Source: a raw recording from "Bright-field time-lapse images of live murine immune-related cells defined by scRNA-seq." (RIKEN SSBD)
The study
The depositors filmed single live mouse cells without labels, then isolated each with an automated cell picker and assigned its type by single-cell RNA sequencing. One set covers three cell lines (T cell, leukemia, hematopoietic progenitor); the other, which includes this movie, covers primary peripheral blood mononuclear cells (CD4+ T, CD8+ T and B cells).

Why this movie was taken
It is one recording of many, made to pair the bright-field appearance of individual cells over time with a sequencing-defined type. This cell was typed as a primary blood B cell. No treatment, stimulus or control is recorded; medium, temperature and substrate are unknown. Imaging was transmitted light on a Nikon Ti2-E, 20x objective, one focal plane: 30 frames, 1 min apart, 0 to 29 min. Grey levels are optical contrast and depend on focus; there is no reporter. The field is a 32 x 32 µm crop, enlarged 4x (bicubic) to 0.08 µm per pixel, with fixed contrast and no frames dropped or averaged. The crop appears to be re-centred on the cell in each frame (inferred), so travel across the dish cannot be read. Any other cell in view is of unknown type.

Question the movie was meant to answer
What do the outline, size, internal texture and optical contrast of this cell look like over 29 min, and do any of them change?

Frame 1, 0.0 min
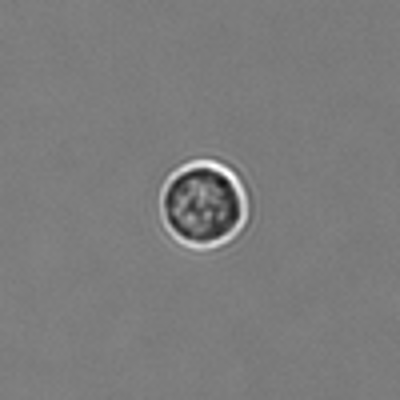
This is a single primary mouse B cell from blood, a small lymphocyte whose nucleus normally fills most of its volume, leaving a thin rim of cytoplasm with a few mitochondria. Beneath the plasma membrane, a contractile actin cortex keeps such a cell round in suspension. In other work, resting B cells stay small and quiescent until antigen engages the B-cell receptor, whereas chemokines or adhesive surfaces can make them polarise and crawl. No stimulus is recorded here, so the movie asks how stable an unlabelled B cell's shape and texture are over half an hour; its identity comes from sequencing, not from this image.

At the start the cell looks intact and unpolarised. It is about 6–7 µm across, which fits a resting lymphocyte better than an enlarged, activated blast, and it has no uropod, lamellipodium or blebs. The outline is nearly circular except for a slight corner on one flank, perhaps a small cortical irregularity or weak contact with the substrate. The mottled interior probably combines clumped heterochromatin with overlying organelles, but bright field cannot separate them or locate the nuclear edge. The sharp, refractile border argues against gross lysis, though it does not prove viability. No neighbour touches the cell.

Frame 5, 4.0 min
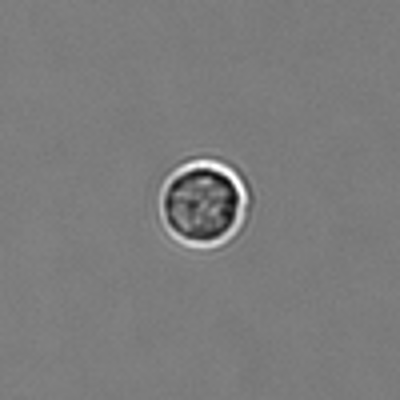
The B cell keeps its small, rounded form, but its surface is less quiet than the first view suggested. A projection about 1 µm long stands out from one flank at 1 min, is barely detectable about 15° further round at 2 min, and stands out again some 25° beyond that at 3 min; by 4 min only a slight corner on the opposite flank interrupts the outline. The cell is briefly a little oval at 2 min, then round again at nearly its starting size, as expected if the actin cortex still holds it under tension.

The stepwise shift along one flank suits a single projection carried round, and in and out of the focal plane, by a loosely attached cell turning in the medium. The internal mottling is also rearranged over these three minutes, though no simple in-plane turn matches it, so some tilt would be needed. Alternatively, actin-driven protrusions or small blebs may form and retract at neighbouring sites, or a particle may be stuck to the surface. One-minute sampling cannot separate these. No lasting front or uropod forms, so the cell has not polarised to crawl.

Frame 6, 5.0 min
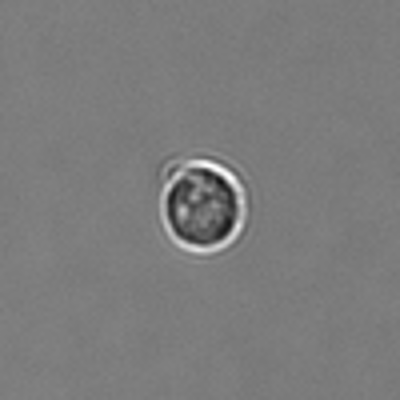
The B cell again has a small protrusion at its surface: within a minute, a rounded cap about 1 µm high has appeared some 120° round from the corner seen at 4 min and within about 45° of where the 1 min projection stood. Its thin, faint border suggests a pocket of clear cytoplasm more than a dense adherent particle, although focus affects this contrast. The main cell border continues beneath its base, as expected for a bleb, where membrane lifts off the actin cortex and cytoplasm is pushed in by internal pressure. In other cells, blebs inflate for about 10–30 s and are pulled back over 1–2 min (PMC4632591), fast enough to fit this coming and going. A small actin-driven ruffle, or one persistent projection turning back into view, remains possible.

The body is now slightly oval, and its internal mottling is rearranged, so some rotation is likely. The small distortion and sharp border argue against swelling or lysis, and one local protrusion does not amount to polarisation or the widespread blebbing typical of apoptosis.

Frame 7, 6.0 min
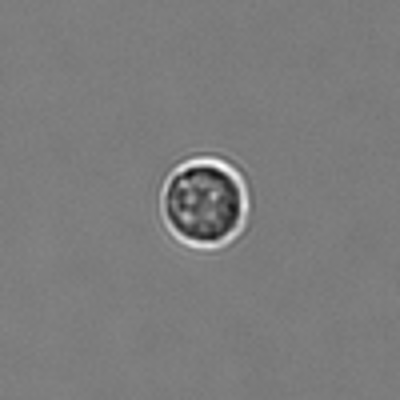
The B cell has lost its surface cap within a minute, and its border now runs unbroken across that site, leaving only a slight flattening of the inner edge. This fits a bleb that has retracted: in other cells, actin and myosin reassemble beneath the bare membrane and pull it back. The timing is right, but no intermediate stage was caught.

The bright and dark patches inside the cell have not been reshuffled this time. They keep their arrangement and have turned together by about 30° in the plane of view, bringing several bright spots to lie along the flank below the former cap. If the surface turned with them, the cap would only have moved along the outline and should still be visible, and a large tilt would have broken up the pattern. Real retraction is therefore the better explanation, although an attached particle could have come off, and the contents could have turned without the cortex. The body is rounder, with no clear change in size. A cap that small would hold only about 1% of the cell's volume, so its loss would not measurably change the diameter. The cell still shows no sign of polarising or lysing.

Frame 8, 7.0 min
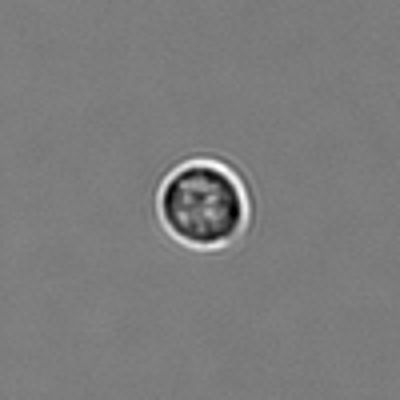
The B cell has smoothed over the site of its former cap: the slight flattening there is gone, and the flank is evenly curved. This fits a cortex that is again continuous and under tension, though actin itself is not visible. Opposite that site, a short arc of the border has faded and ends in a slight notch. It could be the base of another shallow bleb or a small ruffle, but no distinct projection stands out, and a local tilt or focus change could dim the border in the same way.

The bright patches and the dark spot near one flank keep their places relative to one another and to the outline, so the cell has hardly turned this minute. Judged against a faint fixed camera pattern in the background, it has nevertheless shifted by about 2 µm, roughly toward the flank with the faded arc. That would be a slide without rolling, from its own movement or the medium, unless the stage itself shifted. The cell looks slightly wider, by a few tenths of a micrometre at most, while its dark rim has deepened, which points to focus more than swelling. It remains unpolarised.

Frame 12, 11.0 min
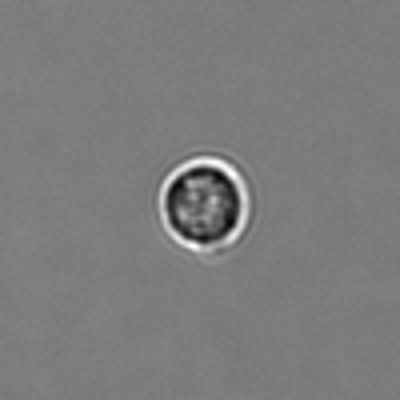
The B cell remains round and unpolarised, but its surface again makes a small, local outward change. The faded arc from 7 min has regained its bright border by 8 min without becoming a distinct projection, while a slight corner appears on the adjacent flank. At 9 min the outline is smooth. One side then dims and flattens slightly at 10 min, and by 11 min a faint cap, less than 1 µm high, stands out there with the cell border weakened beneath it.

The dimming just before the cap could mark membrane starting to lift from a weakened cortex, as in a bleb, or a small actin-driven ruffle. A persistent projection turning into focus is less likely, because the internal mottling stays recognisable through most of the interval, with a turn of about 10° from 8 to 9 min and none from 10 to 11 min, when the cap appears. Only from 9 to 10 min is the match poor enough to allow a larger turn. The diameter shows no clear change, and the cap's small size argues against generalised blebbing or lysis.

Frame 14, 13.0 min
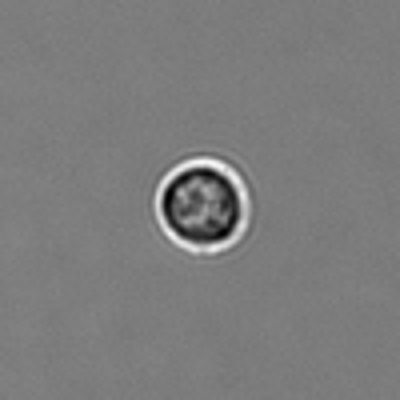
The B cell appears to take back its latest surface cap over about two minutes, and this time an intermediate stage is visible. At 12 min only a fainter, shallower trace remains, shifted a short way along the border, and the edge beneath the original site is bright again. By 13 min the trace is gone, leaving a small notch near that site. Fading in height while the border recovers fits a bleb whose cortex is rebuilt beneath the membrane and pulls it in, but the sideways shift also fits a projection carried out of view as the cell turns.

The interior is rearranged from 11 to 12 min, so turning is plausible then. A darker region on one side stays roughly in place from 12 to 13 min, when the cap disappears, arguing against a large turn at that step. The coarser mottling and slightly wider border at 13 min could reflect a focus shift, so they are weak evidence for swelling. The cell remains round and unpolarised.

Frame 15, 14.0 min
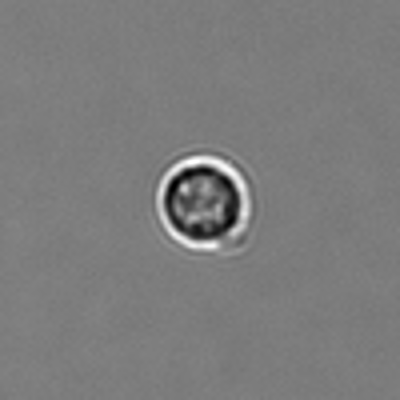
The B cell pushes out another cap, about 1 µm high, within a minute of its last one disappearing. It stands on the flank next to the notch seen at 13 min, within about 30° of where the cap of 11–12 min stood, so the same side of the cell has given way again. The cap has a thin, faint edge and is mostly as pale as the medium. This fits a bleb filled with clear cytoplasm, with the dense nucleus left behind. The bright cell border is now interrupted beneath the cap, perhaps where membrane has lifted from a weakened or torn cortex, though overlapping edges or focus could also break it. A thin actin ruffle remains possible.

A bright internal spot stays within about 10° of its place, so a large in-plane turn probably did not bring this cap into view; a tilt could still have done so, since some deeper mottling changed. The body keeps its size and round shape, so this is another local surface event, without polarisation, swelling or widespread blebbing.

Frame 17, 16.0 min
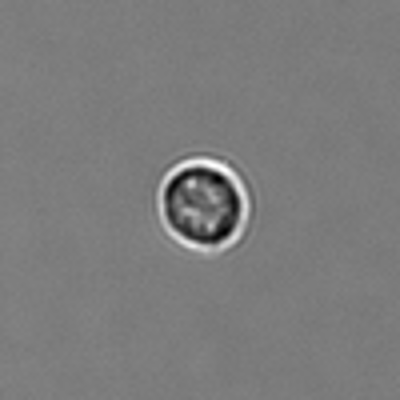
The B cell takes back its cap within a minute. At 15 min the border is bright and continuous across the former gap and the body is nearly round, as expected if cortical actin and myosin have resealed beneath a bleb and pulled it in. The bright internal spot and the surrounding mottling keep their arrangement and have turned together by only about 14°. So small a turn could not have hidden the cap, and a tilt large enough to do so should have disturbed the pattern. Real retraction is therefore the best reading.

By 16 min the cell is slightly oval, and the border at its narrower end, some 25° from the old cap site, is dim and faintly drawn out. This may be the start of another shallow bleb from a weak cortex, or simply a slight change of view. The mottling has turned by a similar further step, nearly 30° in all since 14 min and in the same direction as the weak site. Because the whole pattern moves as one, the nucleus and its surroundings, or the entire cell, are turning; separate organelle movements would not keep it intact. Size is unchanged, and one mild elongation is not polarisation.

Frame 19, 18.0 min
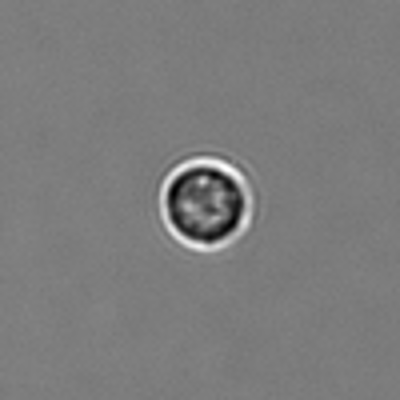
The B cell rounds up again without turning the weak site seen at 16 min into a full cap. By 17 min the mild elongation is gone and the drawn-out end has pulled in, as expected if cortical tension overcame a shallow bulge, though a small tilt could also hide it. The cortex may not be fully even: the border beside that site is still paler at 17 and 18 min, and a slight inward-facing point marks the site at 18 min.

The bright internal spot moves about 10° per minute around the cell, and the rest of the mottling moves with it as one pattern. The cell contents, most likely the nucleus with what surrounds it, are therefore turning slowly. The weak stretch of border does not follow and stays on the same side. Either the contents turn inside a cortex that stays put, or the whole cell turns while its surface keeps yielding in one direction. The slightly thicker border at 18 min could be focus; swelling and polarisation are not evident.

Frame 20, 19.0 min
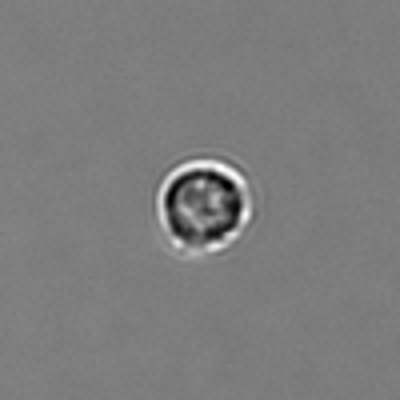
The B cell again lets its surface give way locally, now beside the site that looked weak at 16–18 min. Over about 2.5 µm the border breaks, and a faint, shallow bulge less than 1 µm high extends through the gap. This suits a bleb, with membrane detaching from a weakened or torn cortex and pale cytoplasm pushed outward. The dark inner rim also thins behind the gap, and a pale internal patch has lengthened into a streak leading toward it, perhaps cytoplasm or organelles shifting into the opening, though focus could create part of this.

The bright internal spot, the central dark spot and the pale patch beside it keep their relative places, so a large turn or tilt is unlikely to have brought the bulge into view. This is among the best evidence so far for real surface deformation, though an actin ruffle remains possible. The neighbouring border is slightly beaded and notched, perhaps from uneven cortical tension. The rest stays smooth, without swelling, polarisation or widespread blebbing.

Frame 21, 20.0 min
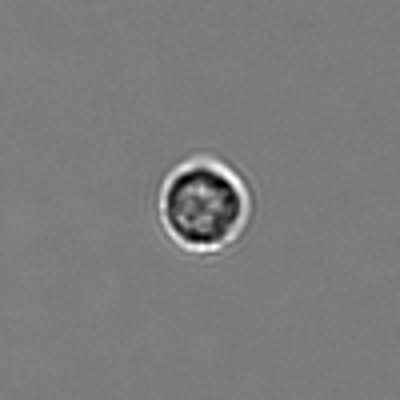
The B cell has taken back the bulge within a minute: the border is bright and continuous across the former gap, the dark inner rim behind it has returned, and the pale streak leading there is gone. This fits a bleb whose cortex has been rebuilt and pulled in by actin and myosin, though no intermediate stage was caught.

Almost directly across the cell, the border is now dimmer and drawn out by less than half a micrometre into a blunt point. It may be a shallow new bleb where the cortex has weakened, or a small ruffle. A roll of the cell could also carry a bulge out of view or across the outline. A bright spot still lies within about 0.6 µm of the old one, but the rest of the mottling no longer matches at any angle, so that spot is a weak landmark and turning or tilt cannot be excluded at this step. The new point is the exception to a pattern: the caps and weak stretches of 11–19 min all lay within about 70° of one another on the other side, although the contents had turned by some 45° from 14 to 19 min. Size is nearly steady, with no lasting front or swelling.

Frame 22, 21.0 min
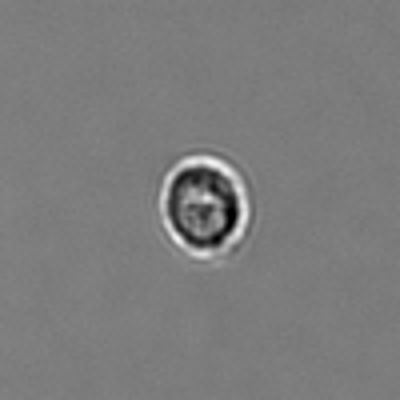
The B cell has become more clearly oval in one minute, about 15–20% longer than wide, as its length increases slightly and its width barely changes. Redistribution of cytoplasm within a deformable cortex fits this better than swelling, though a tilt of a cell that is not quite spherical could look similar. The blunt point seen at 20 min has blended into a broad, bright-edged curve, so that weak spot either resealed or was carried into the elongating end.

Toward the other end, on the side that carried the caps of 11–19 min, the border is dim and notched, with a faint arc less than 1 µm outside it. The cortex there may be yielding again as a shallow bleb; a thin ruffle is also possible. Judged against a faint fixed camera pattern in the background, the cell has moved about 3 µm in two minutes, roughly toward this dim end, after moving less than 1 µm in any minute since 7 min. Crawling or bleb-driven movement would suit that, but flow of the medium or a stage shift could also do it. The mottling fits best with an in-plane turn of about 45°, so rotation contributes. Ovalness has come and gone before, so this is not yet polarisation.

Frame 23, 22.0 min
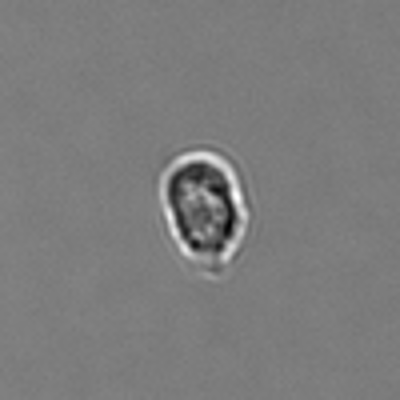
The B cell now changes its whole shape instead of only budding at the surface. The body lengthens to about 9 µm and narrows to just over 6 µm, so cytoplasm is being redistributed along one axis without swelling. At the narrower end, the faint arc seen at 21 min has grown into a cap about 1 µm high, with the bright border and dark inner rim interrupted beneath it. This site has enlarged over two frames and now lies on the long axis, on the same side as most caps since 11 min.

Contraction of cortical actomyosin along the flanks, with pressure released through a weak end, could produce this shape; a new corner on one flank suggests uneven tension. Tilt of a flattened cell could also narrow its profile, but the internal mottling keeps its pattern with hardly any turn this minute, making a large turn or tilt less likely. This may be early polarisation. Judged against the camera's fixed background pattern, the cell has moved just over 3 µm since 19 min, roughly toward the capped end, which would make that end a front if the cell is moving itself. Drift or a stage shift is not excluded, and one frame of elongation cannot establish a lasting axis.

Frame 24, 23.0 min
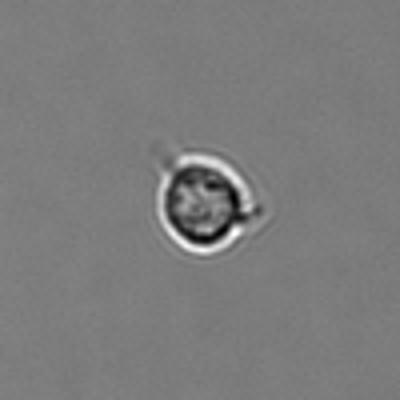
The B cell gives up its elongation within a minute and rounds back to about 7.5 by 8 µm. The capped end has closed under a bright border and dark inner rim, as expected if cortical tension rebuilt there and pushed cytoplasm back, so the possible early polarisation at 22 min now looks like a transient distortion.

Its surface instead yields at two places at once. At the flank corner seen at 22 min, the border has opened and dark material continues from the inner rim into a short neck, with a dark spot and a faint edge 1–1.5 µm outside. Roughly 135° around the cell, a second gap carries a faint projection 1.5–2 µm long. Pressure released by contraction may have moved to the next weak sites, as in blebbing, though thin actin protrusions are possible and the dark neck could be denser cytoplasm or focus. The dark internal patch near the flank stays in place, arguing against a large in-plane turn. Two local sites still fall short of apoptotic blebbing.

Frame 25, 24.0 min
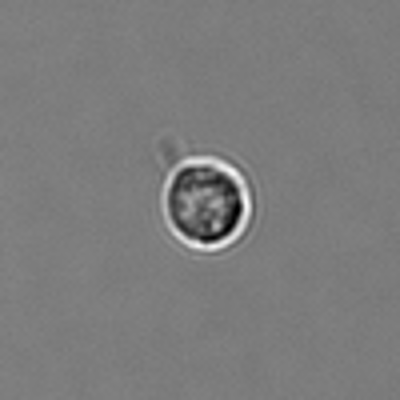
The B cell resolves its two surface sites differently. At the flank, the gap, dark neck and outer spot are gone and the border is continuous again, as expected if a rebuilt actomyosin cortex closed a bleb and drew its contents back. A thick dark rim remains just inside that site, perhaps cytoplasm that was pulled in, though focus also affects it.

The other projection persists and is now clearer, a blunt finger about 2–2.5 µm long, while the cell border has become bright and continuous beneath it. It may be a bleb narrowing at its base as the cortex re-forms there, or an actin-supported protrusion. It could also lie above or below the focal plane, with the border merely overlapping its base. The internal mottling keeps its pattern and turns by about 20°, whereas the finger shifts by somewhat under 10° the other way. A tilt large enough to bring the finger into view is therefore unlikely, and the finger does not simply ride on the turning contents; it may be held from outside, for example by a weak attachment.

The body is rounder and slightly smaller, without lysis. One finger lasting two frames does not show whether the cell has polarised.

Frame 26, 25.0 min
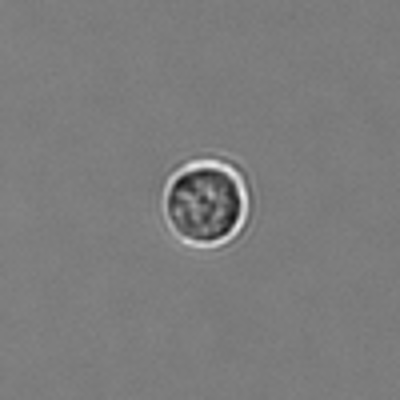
The B cell has lost its long finger within a minute and rounded up into its smoothest outline since the shape change at 22 min. The border is continuous where the finger stood, and no stub or free fragment is in view. Judged against the camera's fixed background pattern, the cell has at the same time moved about 2.4 µm, roughly in the direction the finger pointed and by about the finger's length. The body may have been pulled up to an attached tip as the finger shortened, or contents may have flowed into it. Flow of the medium or a stage shift could also explain the step, with the finger separately retracted as a bleb or disassembled. A tilt may instead have hidden it, since most of the mottling has rearranged.

The body is now about 6.8 by 7.1 µm, its second small decrease since 23 min and close to its starting size. Regaining the finger would add only 1–2% to the volume, so the narrower profile more likely reflects a tauter cortex making the cell rounder and thicker, or focus, than real water loss. The thick dark rim near the resealed flank is thinner and paler, perhaps as cytoplasm evens out. The finger was therefore not a lasting sign of polarisation.

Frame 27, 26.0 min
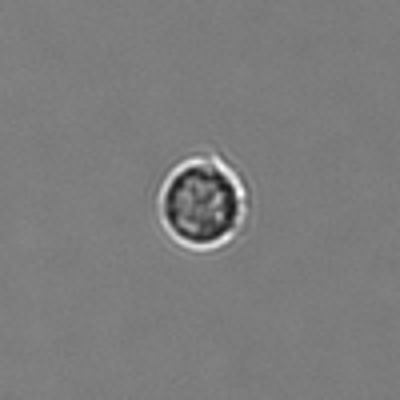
The B cell's smooth outline lasts no more than a minute before its surface gives way at two places again. At one, the border is broken and its two ends no longer meet: one lifts about half a micrometre clear of the body as a short, sharp point, with a pale wedge indenting the dark inner rim below. That looks less like the earlier rounded caps and more like a small ruffle or membrane fold seen edge-on, though membrane peeling from a torn cortex at the edge of a bleb is also possible. About a quarter-turn away, the border is dim and beaded over roughly 2 µm, perhaps a second weak or ruffling stretch.

The cell has also moved another 2.4 µm or so against the camera's fixed background pattern, in the same direction as during the minute before, and the point stands about 40° from that heading. Self-driven movement is possible, as are flow and a stage shift. The flank between the two sites is straightened, suggesting uneven cortical tension. The mottling has rearranged and the dark rim is thicker all round, so tilt or focus change may contribute. The body stays near 7 µm, so the tauter state suggested at 25 min was brief, and neither swelling nor a polarised shape is evident.

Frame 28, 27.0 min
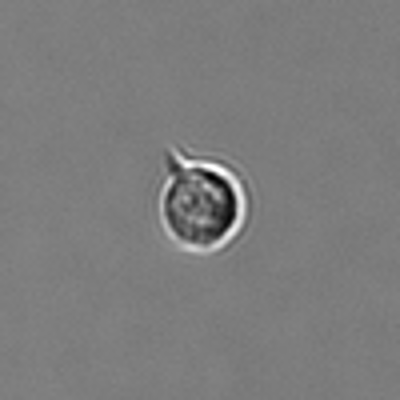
The B cell now carries a sharp, tapering spike about 2 µm long, roughly 45° around the cell from the short point of 26 min and on the side where the blunt finger stood at 24 min. The border opens at its base, and dark material runs from the inner rim into it, so it looks continuous with the cell body and not like a stuck particle. A narrow point fits an actin-supported protrusion, or a membrane fold seen edge-on, better than a rounded, pressure-driven bleb. A membrane tether pulled from an attachment is also possible.

The mottling as a whole does not match the previous minute after any single in-plane turn. The cell may have rolled or tilted, carrying the earlier point round as it lengthened or came into view, but the interior does not show this, and a newly formed spike is equally possible.

The beaded stretch has smoothed, but a corner has appeared roughly opposite the spike. The dark rim is now much thicker on one side, perhaps from tilt or redistributed contents. Body size is steady, and one spike in one frame is not polarisation.

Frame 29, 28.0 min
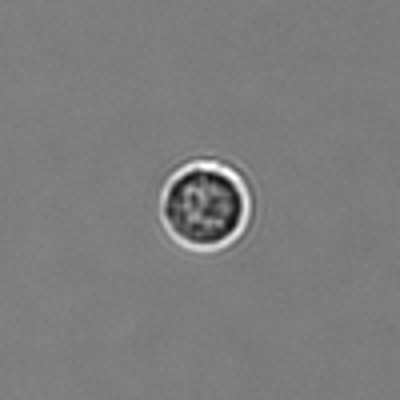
The B cell takes back its spike within a minute and becomes almost circular again, about 7.2 µm across. The border and dark inner rim are continuous where the spike stood, with no stub or free fragment in view. If actin bundles supported it, they probably disassembled and cortical tension drew the membrane in; a fold could have flattened, or a tether snapped back. No intermediate stage was caught.

The internal mottling gives no help in choosing: a dark spot near the centre may be the same one, but the pattern as a whole does not carry over from 27 min, so a turn or tilt that hid the spike cannot be ruled out.

The corner opposite the spike has also smoothed, and the rim is now more even around the cell, as expected if tension and contents evened out, though focus could contribute. Only a small inward notch remains about 30° from the spike site. The protrusion was therefore transient, and neither swelling nor lasting polarity is evident.

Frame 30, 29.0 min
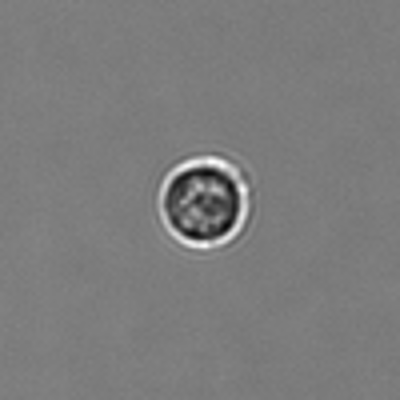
The B cell ends the movie round and unpolarised, with its surface still slightly uneven. On a flank that was smooth at 28 min, the border now dips and dims beside a small bright bead, while the dark inner rim stays continuous beneath. This could be a low ruffle or fold, or a patch of cortex beginning to weaken or finishing repair, but no distinct projection stands out and a tilt could give the same look. The 28 min notch has smoothed, and the new site lies roughly 50° away. The mottling has rearranged, so some rotation or focus change is likely.

Over 29 min the cell stays near 7 µm, without sustained swelling, visible lysis or a lasting front. Its surface repeatedly deforms and recovers, usually within one or two minutes. From 11 to 22 min most sites lie on one side; later ones lie on several sides. Against the camera's fixed background pattern, the cell ends within about 1 µm of where it began, after excursions of several micrometres. An active actomyosin cortex probably drives much of this, through blebs and perhaps actin protrusions, but without an actin label or faster sampling, neither mechanism nor trigger can be established.

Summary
This primary mouse B cell behaves like a small, loosely held lymphocyte: cortical tension probably keeps it round, while weak spots in the cortex let the surface give way briefly. It measures about 7 µm at 0 min and again at 29 min. In between, small projections and caps about 1 µm high come and go, for example at 1–3, 5, 11, 14 and 19 min, mostly within one or two minutes. From 11 to 22 min nearly all lie on one side, within about 70°, although the cell's contents turn by some 45° from 14 to 19 min.

From 21 min the distortions grow. The cell lengthens to about 9 µm at 22 min, rounds up at 23 min as two sites open, carries a finger 2–2.5 µm long at 24 min and a tapering spike at 27 min, then is nearly circular at 28 min. A faint camera pattern in the background, used as a fixed reference, indicates that the cell moves about 4 µm toward the capped side from 19 to 23 min, then about 5 µm back, toward the finger's side, from 24 to 26 min. Stage shifts or flow could contribute. Rounded caps with a broken border fit blebs, in which pressure lifts membrane off the cortex and actomyosin later pulls it back. The finger and spike may instead be actin-supported. No label shows the cortex directly.

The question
The movie answers this partly. The outline is nearly circular (0, 28 and 29 min) but is repeatedly interrupted by local projections (5, 11, 14, 19, 23, 24 and 27 min) and by one clear elongation (22 min). Size shows no lasting change: the body is about 7.1 µm at the start, reads 7.4–7.6 µm from 7 to 19 min, 7.0 µm at 25 min and 7.3 µm at the end. The wider frames also have a deeper dark rim, so focus is the likelier cause. The mottled interior is not simply reshuffled. At several steps (5–9 and 14–19 min, and 21–24 min) it keeps its pattern while turning by 0–30° per minute; at 0–3, 19–20 and after 24 min it changes beyond recognition, as a roll, tilt or focus change would do. The bright border and dark inner rim persist, opening locally at several projections. Outline changes are therefore clear, whereas lasting changes in texture or contrast are not shown. One cell cannot show what is typical of B cells.

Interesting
1. The border often opens beneath a projection and closes as it disappears (14–15, 19–20 min). This could be cortical detachment and repair. I am fairly confident of real deformation for the loss of caps at 5–6 and 14–15 min and the bulge of 19 min, because the contents kept their pattern across those steps; less so of blebbing. Imaging F-actin and membrane every second, with and without blebbistatin, would test it.

2. The caps of 11–22 min favour one side, and the cell then elongates and shifts toward that side before reversing. It might be weakly attached and starting to polarise without sustaining it, or responding to contact, handling or light; passive drift is also possible. Confidence is moderate for the displacement, low for the cause. Longer recordings of many B cells at different light doses, with a fixed mark on the dish, would help.

3. Projections differ in form: rounded caps, a blunt finger (24 min) that outlasts the reclosing of the border at its base and vanishes as the cell moves about its length in that direction, and a spike (27 min). They may reflect different mechanisms, or one structure seen at different tilts. I am confident of the shapes, not the causes. Three-dimensional imaging with an Arp2/3 or formin inhibitor could separate them.

